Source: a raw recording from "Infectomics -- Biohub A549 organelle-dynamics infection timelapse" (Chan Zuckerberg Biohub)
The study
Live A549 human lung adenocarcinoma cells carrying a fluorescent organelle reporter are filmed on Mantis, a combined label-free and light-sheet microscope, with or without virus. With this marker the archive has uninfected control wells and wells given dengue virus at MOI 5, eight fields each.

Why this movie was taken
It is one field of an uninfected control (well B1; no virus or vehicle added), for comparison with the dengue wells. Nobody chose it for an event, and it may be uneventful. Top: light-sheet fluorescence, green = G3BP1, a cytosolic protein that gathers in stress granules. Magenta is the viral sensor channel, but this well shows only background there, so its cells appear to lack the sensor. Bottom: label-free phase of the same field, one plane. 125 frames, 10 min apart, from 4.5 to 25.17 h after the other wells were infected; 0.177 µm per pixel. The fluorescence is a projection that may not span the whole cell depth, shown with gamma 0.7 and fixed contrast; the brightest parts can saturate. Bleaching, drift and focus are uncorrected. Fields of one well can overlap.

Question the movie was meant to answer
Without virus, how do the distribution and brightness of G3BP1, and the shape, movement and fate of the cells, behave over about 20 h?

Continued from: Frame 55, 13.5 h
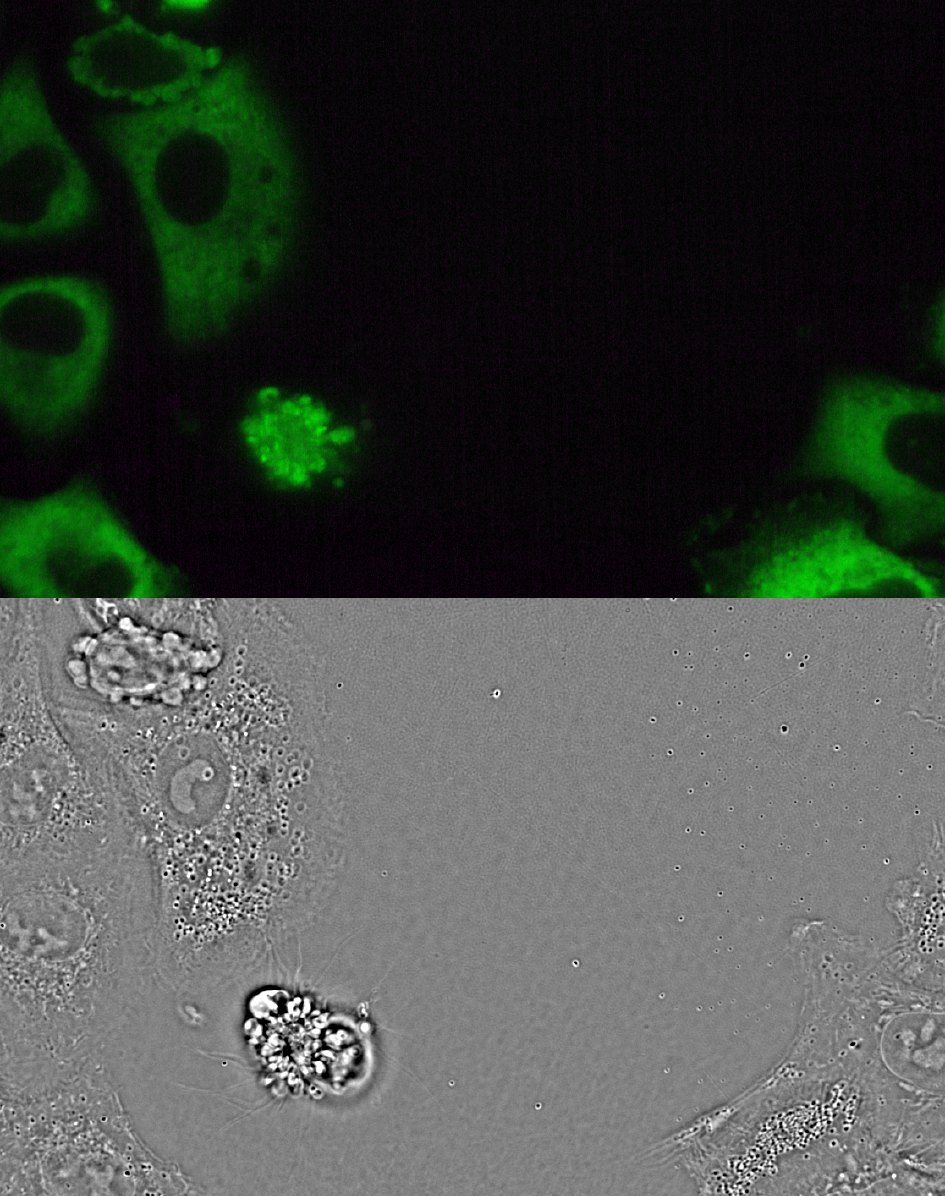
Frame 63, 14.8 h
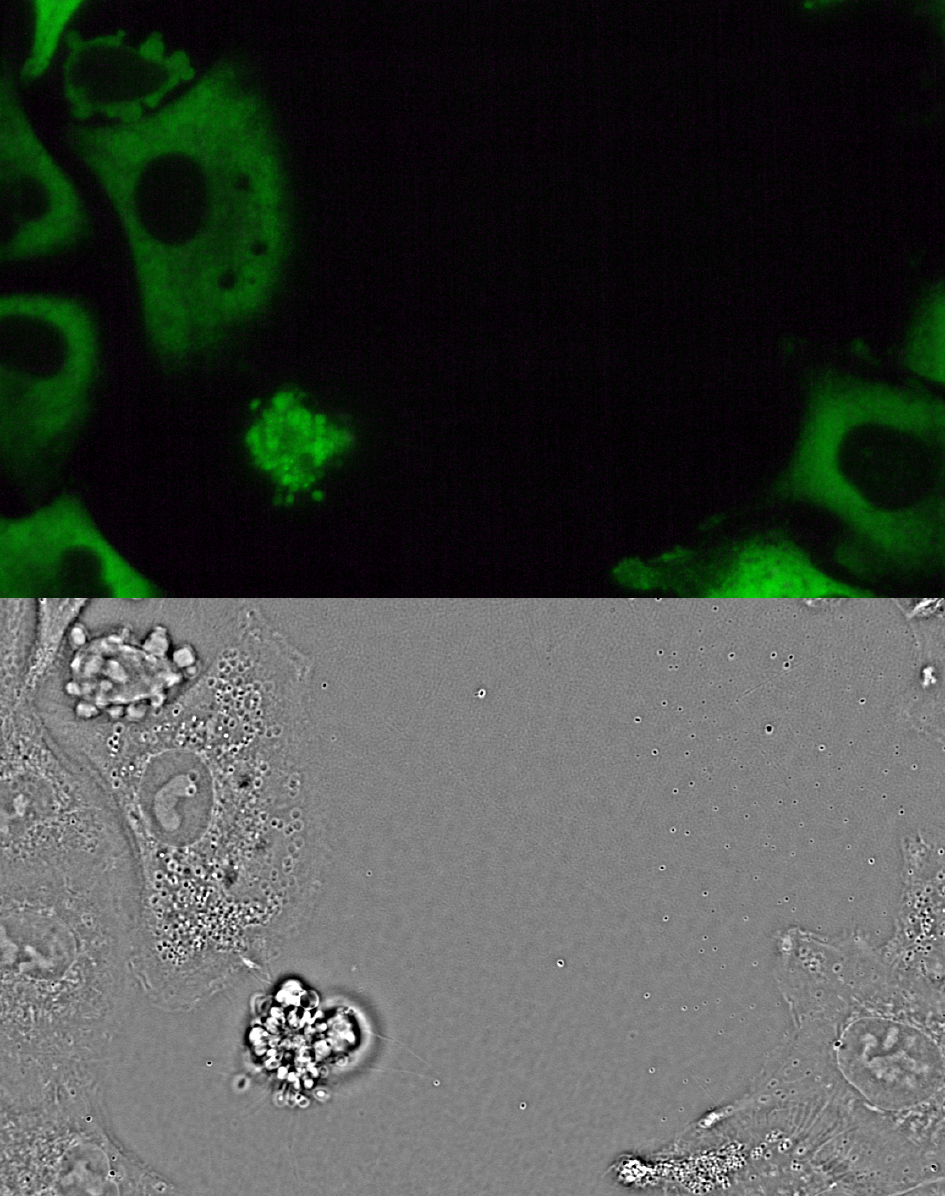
The bottom-right cell polarises into the gap: G3BP1-containing protrusions gather along its free edge by 14.2 h and condense into a thick arm with a dense, bright tip by 14.7 h. Its perinuclear vesicles line up behind that tip, so cytoplasm and organelles, not just lamella, have moved into the arm. Beside it, the tapered cell's tail looks shorter, probably a partial release, and its nucleus returns toward the gap by about 8 µm between 13.5 and 14.8 h. The cell body is now moving forward, even though no large ruffle leads it.

The rounded cell's lobe stays filled from 13.7 to 14.3 h, through frames in which spread cells both blur and sharpen, and is nearly empty of G3BP1 at 14.5-14.8 h. The cell's phase outline also shrinks at 14.5 h, so the lobe has probably partly retracted; the focal shift toward the substrate at the same time would exaggerate this.

The contracted cell regrows large, separate blebs, weakening my suggestion of better pressure control, but its nuclear region still excludes G3BP1. A G3BP1-rich neighbour pushes a process in beside it from 14.2 h. Spread cells show no stress granules.

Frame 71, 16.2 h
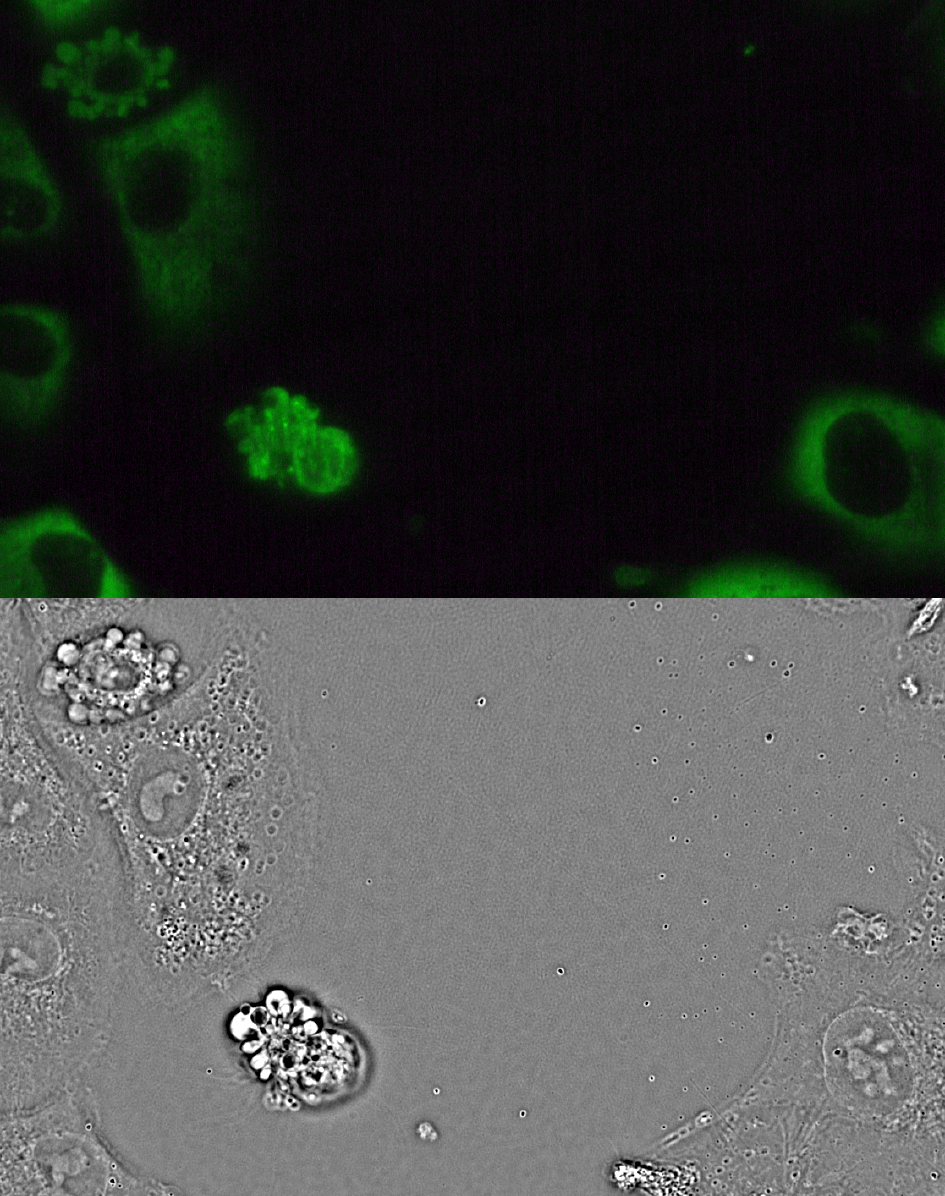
The rounded cell is still intact enough to hold its cytosol and is actively moving a lobe round its surface. The side lobe regains G3BP1 from 15.0 h, now at the upper flank, and is a full sphere by 15.2 h, in phase as well as fluorescence. Between 16.0 and 16.2 h it passes to the lower flank. The cell's landmarks do not turn with it: a swollen bleb with a vacuole stays at the upper left and a cluster of small beads stays beneath the body. The lobe has therefore travelled or been replaced while the tethered body held still, the behaviour expected when membrane peels from the cortex on one side and is drawn back on the other. The swollen bleb contains little G3BP1, so it is dilute or partly cut off. A small fragment nearby may have been shed.

The contracted cell is now ringed by separate blebs, pointing to a weakly attached cortex all around, but its nucleus still shows nucleoli and excludes G3BP1.

The tapered cell keeps ruffling: folds at its upper margin at 15.3 h flatten to a lamella by 15.7 h, and another fold stands inside the edge at 16.2 h. Its nucleus continues slowly toward the gap. The bottom-right arm stops advancing, with its dense tip in place. Spread cells show no stress granules.

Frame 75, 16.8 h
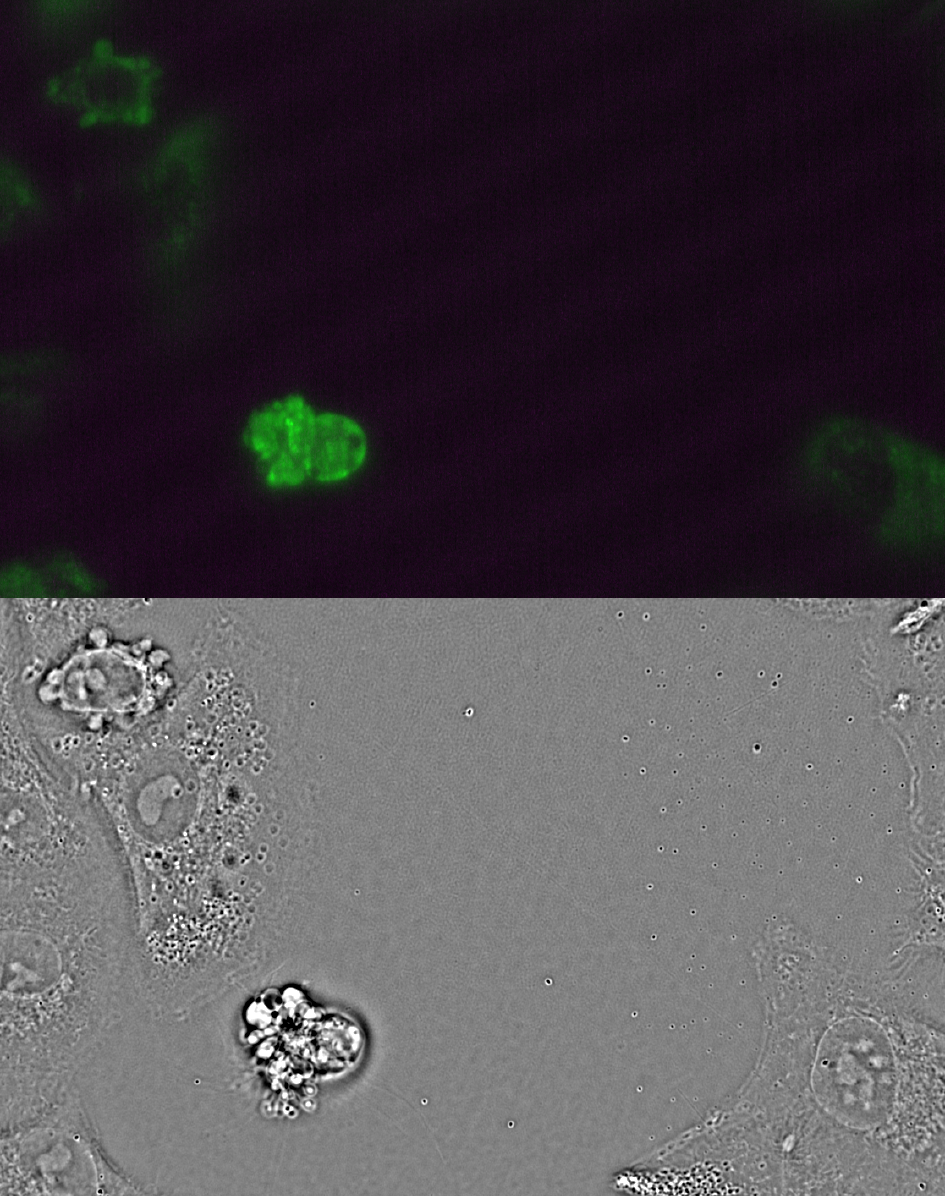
The tapered cell turns its upper ruffle into a spread lamella: the dense fold still stands inside the edge at 16.3 h, but from 16.5 h a flat, fine-textured sheet takes its place and persists to 16.8 h. Folded membrane has probably relaxed as the front gained adhesion, though its nucleus has yet to follow.

The contracted cell carries fewer, smaller blebs by 16.8 h, and phase shows its nucleus as a broad oval with distinct nucleoli. It may be regaining cortical control or flattening slightly, but earlier calm spells did not last, so recovery is unproven.

The rounded cell keeps its G3BP1-filled lobe, which regains a sharp neck at 16.8 h. Spread cells almost vanish from fluorescence then while phase shows them intact, so the light sheet has probably moved above them. The lobe staying bright supports its lying above the substrate. The nearby fragment is gone by 16.3 h, so it was loose. Spread cells show no granules through 16.7 h; 16.8 h is too dim to judge.

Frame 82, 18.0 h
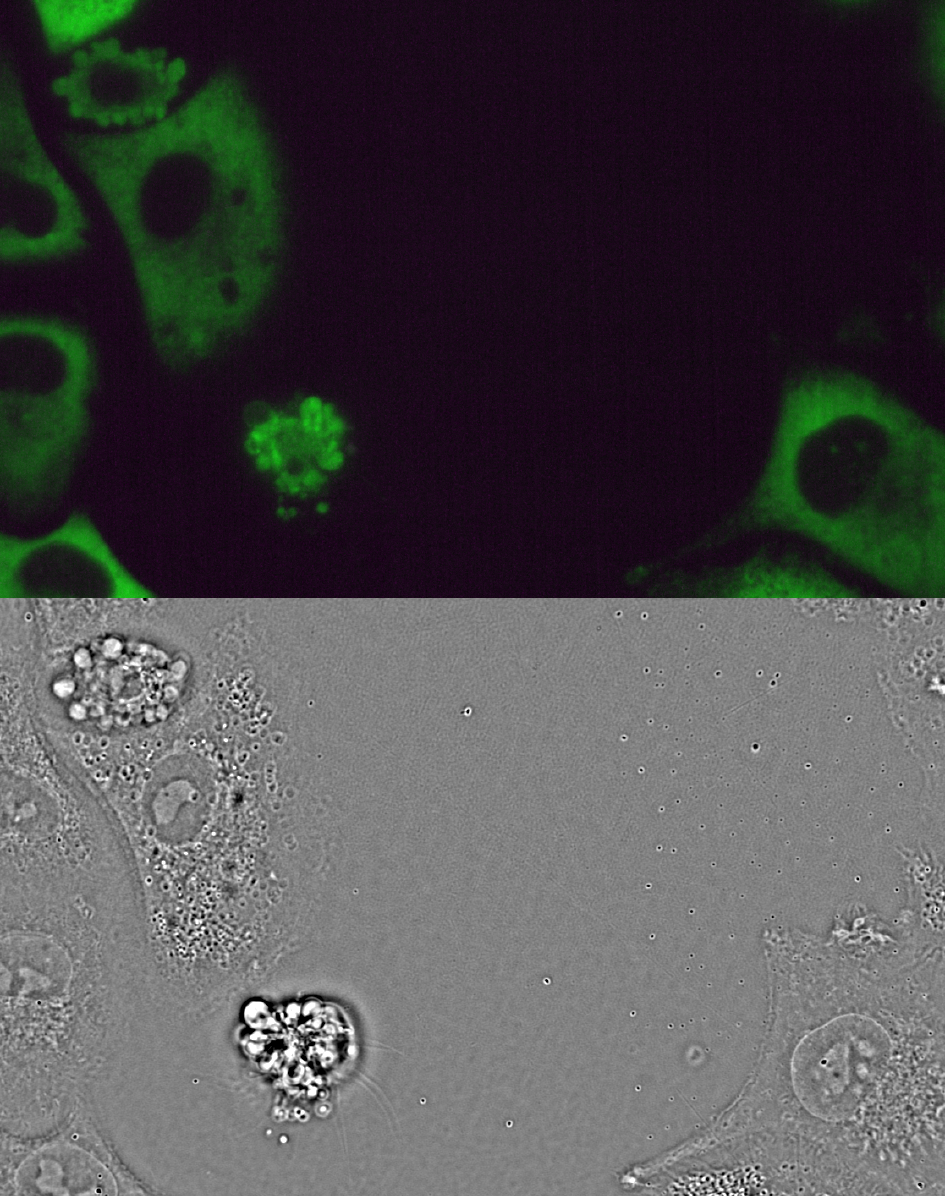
The rounded cell draws its large lobe back toward the body and becomes a more compact rosette. The lobe's sharp neck blurs by 17.0 h; it then looks full in blurred frames and small in sharp ones up to 17.8 h, and by 18.0 h its separate sphere is gone, leaving a shallow crescent in phase. Since the vacuole-bearing bleb at the upper end has kept its place, cortical retraction explains this better than rolling. That bleb, swollen since about 15.3 h, still holds little G3BP1 yet stays distinct in phase, suggesting dilute fluid, a blocked neck or local leakage. The rest still retains G3BP1, so death is unproven.

The contracted cell is again ringed by large, round blebs by 17.7-18.0 h and its nuclear outline is harder to trace, weakening my hint of recovery, though its centre still excludes G3BP1.

The tapered cell's lamella raises a compact ruffle by 17.8-18.0 h while its nucleus creeps about 4 µm toward the gap. Beside its anchored tail, the bottom-right cell's vesicles back away from the arm's tip, so that protrusion is probably retracting. With fluorescence restored, the spread cells show dispersed G3BP1 and no obvious stress granules, supporting focus loss at 16.8 h.

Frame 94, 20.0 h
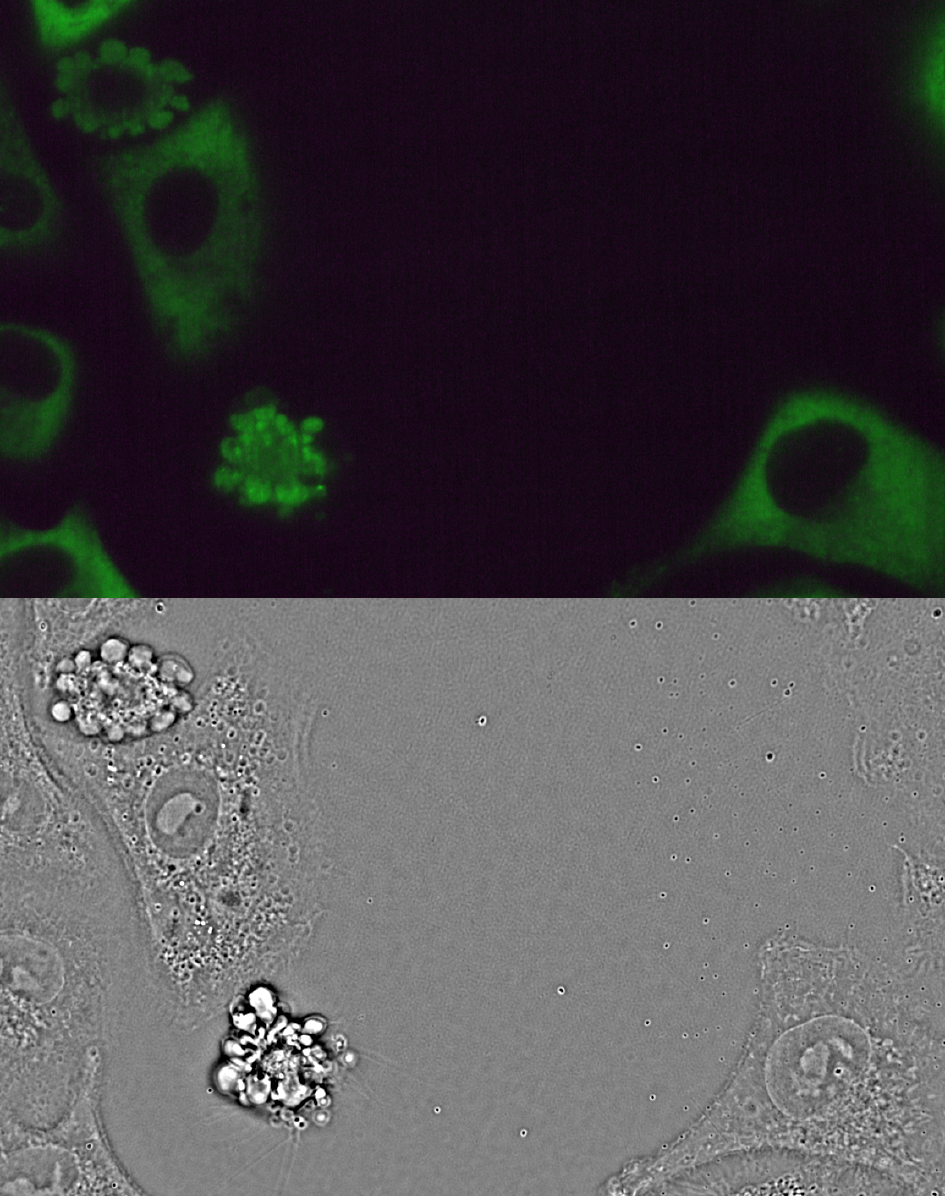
The tapered cell is now moving its nucleus as well as its edges: the nucleus advances about 6 µm into the gap over these two hours, and about 20 µm since its rearmost position at 12.7 h, far more than the nuclei of its neighbours or the substrate debris shift. Its compact upper ruffle disappears by 18.3 h and leaves a flat lamella, while the opposite process broadens at its base. Because the cell body moves toward the side that holds this anchored process, my tail reading is weakened. The bottom-right cell withdraws beneath it, as its retracting arm suggested, perhaps freeing substrate. A G3BP1-rich neighbour reaches the upper-right edge of the field by about 19 h.

The rounded cell shifts toward the large cell's lower end, still trailing fine fibres. Its pale, G3BP1-poor bleb persists throughout, longer than a dynamic bleb usually lasts, so it is probably sealed off or locally leaky. The body's darker centre looks filled with G3BP1 at 18.7 h, emptier at 19.0 h and filled again by 19.7 h, through focus, rotation or mixing into a failing nucleus. The contracted cell stays ringed by blebs around a G3BP1-poor centre.

The lower-left cell raises a lasting upward spike. Spread cells show no stress granules; the large cell's voids blur but persist in phase, indicating focus.

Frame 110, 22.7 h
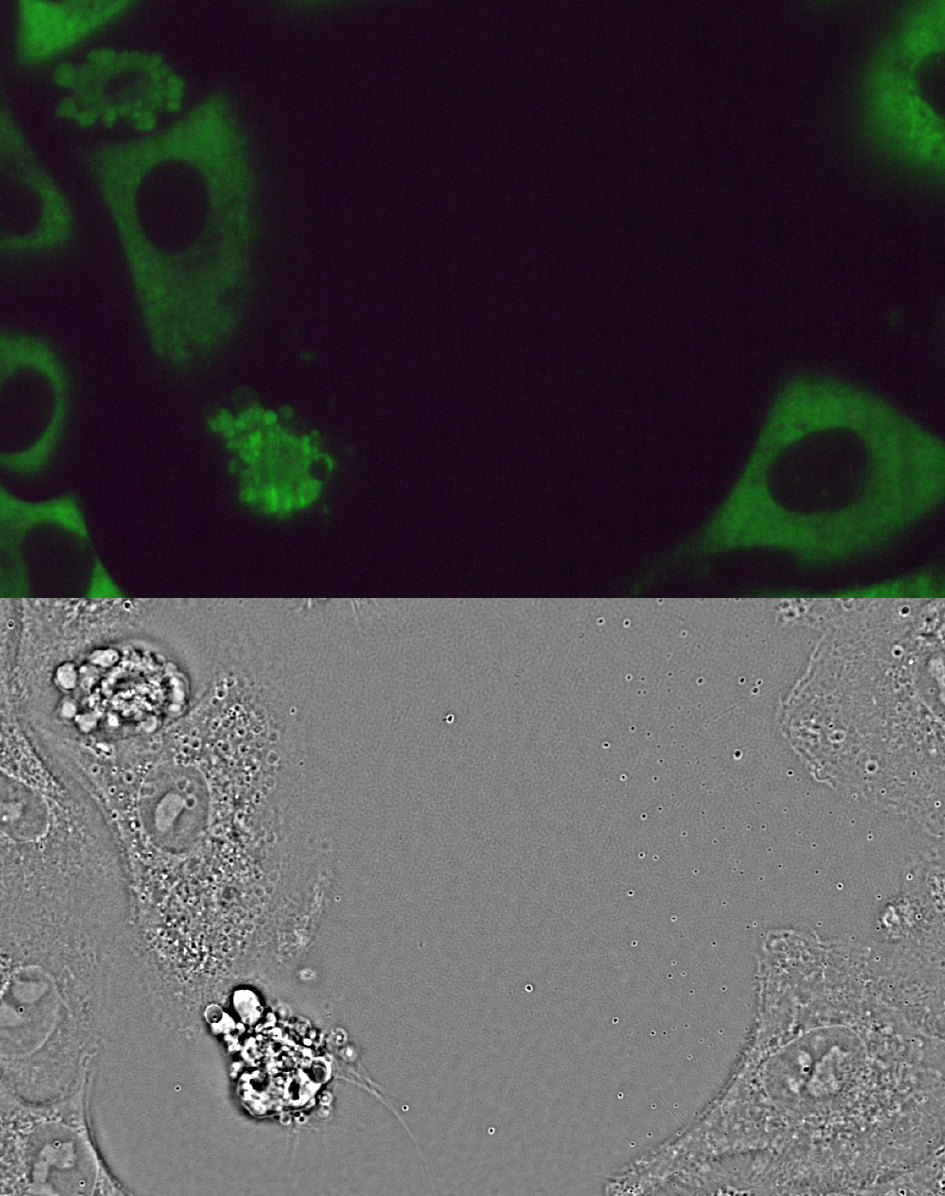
A neighbour is now colonising the edge of the gap. Its G3BP1-rich body, already at the upper-right border at 20.0 h, moves in behind a broad, ruffle-edged lamella; its G3BP1-excluding nucleus comes into view by about 21 h and by 22.7 h much more of its cytoplasm lies inside the field. Another cell's lamella enters along the top by 20.8 h but has withdrawn by 22.7 h, leaving fringes resembling retraction fibres.

The contracted cell shows an intact, off-centre nucleus with nucleoli at 20.5-21.3 h, its organelles crowded to one side, before vesicles obscure it from 21.8 h, probably as the cell rolls or refocuses. Blebbing persists throughout, so it looks alive but unable to spread.

The rounded cell gains a second pale bleb beside the first by 22.2 h and a rimmed cavity on its side; its centre stays G3BP1-filled. This favours progressive failure, though it still retains protein and trails fibres.

The tapered cell stops advancing and holds the position it had reached, its nucleus wandering within a few micrometres while debris slides past. Its earlier advance was therefore a single excursion, not sustained migration. Spread cells show no obvious stress granules, and the sensor-channel flash at 21.8 h comes from passing crystalline debris.

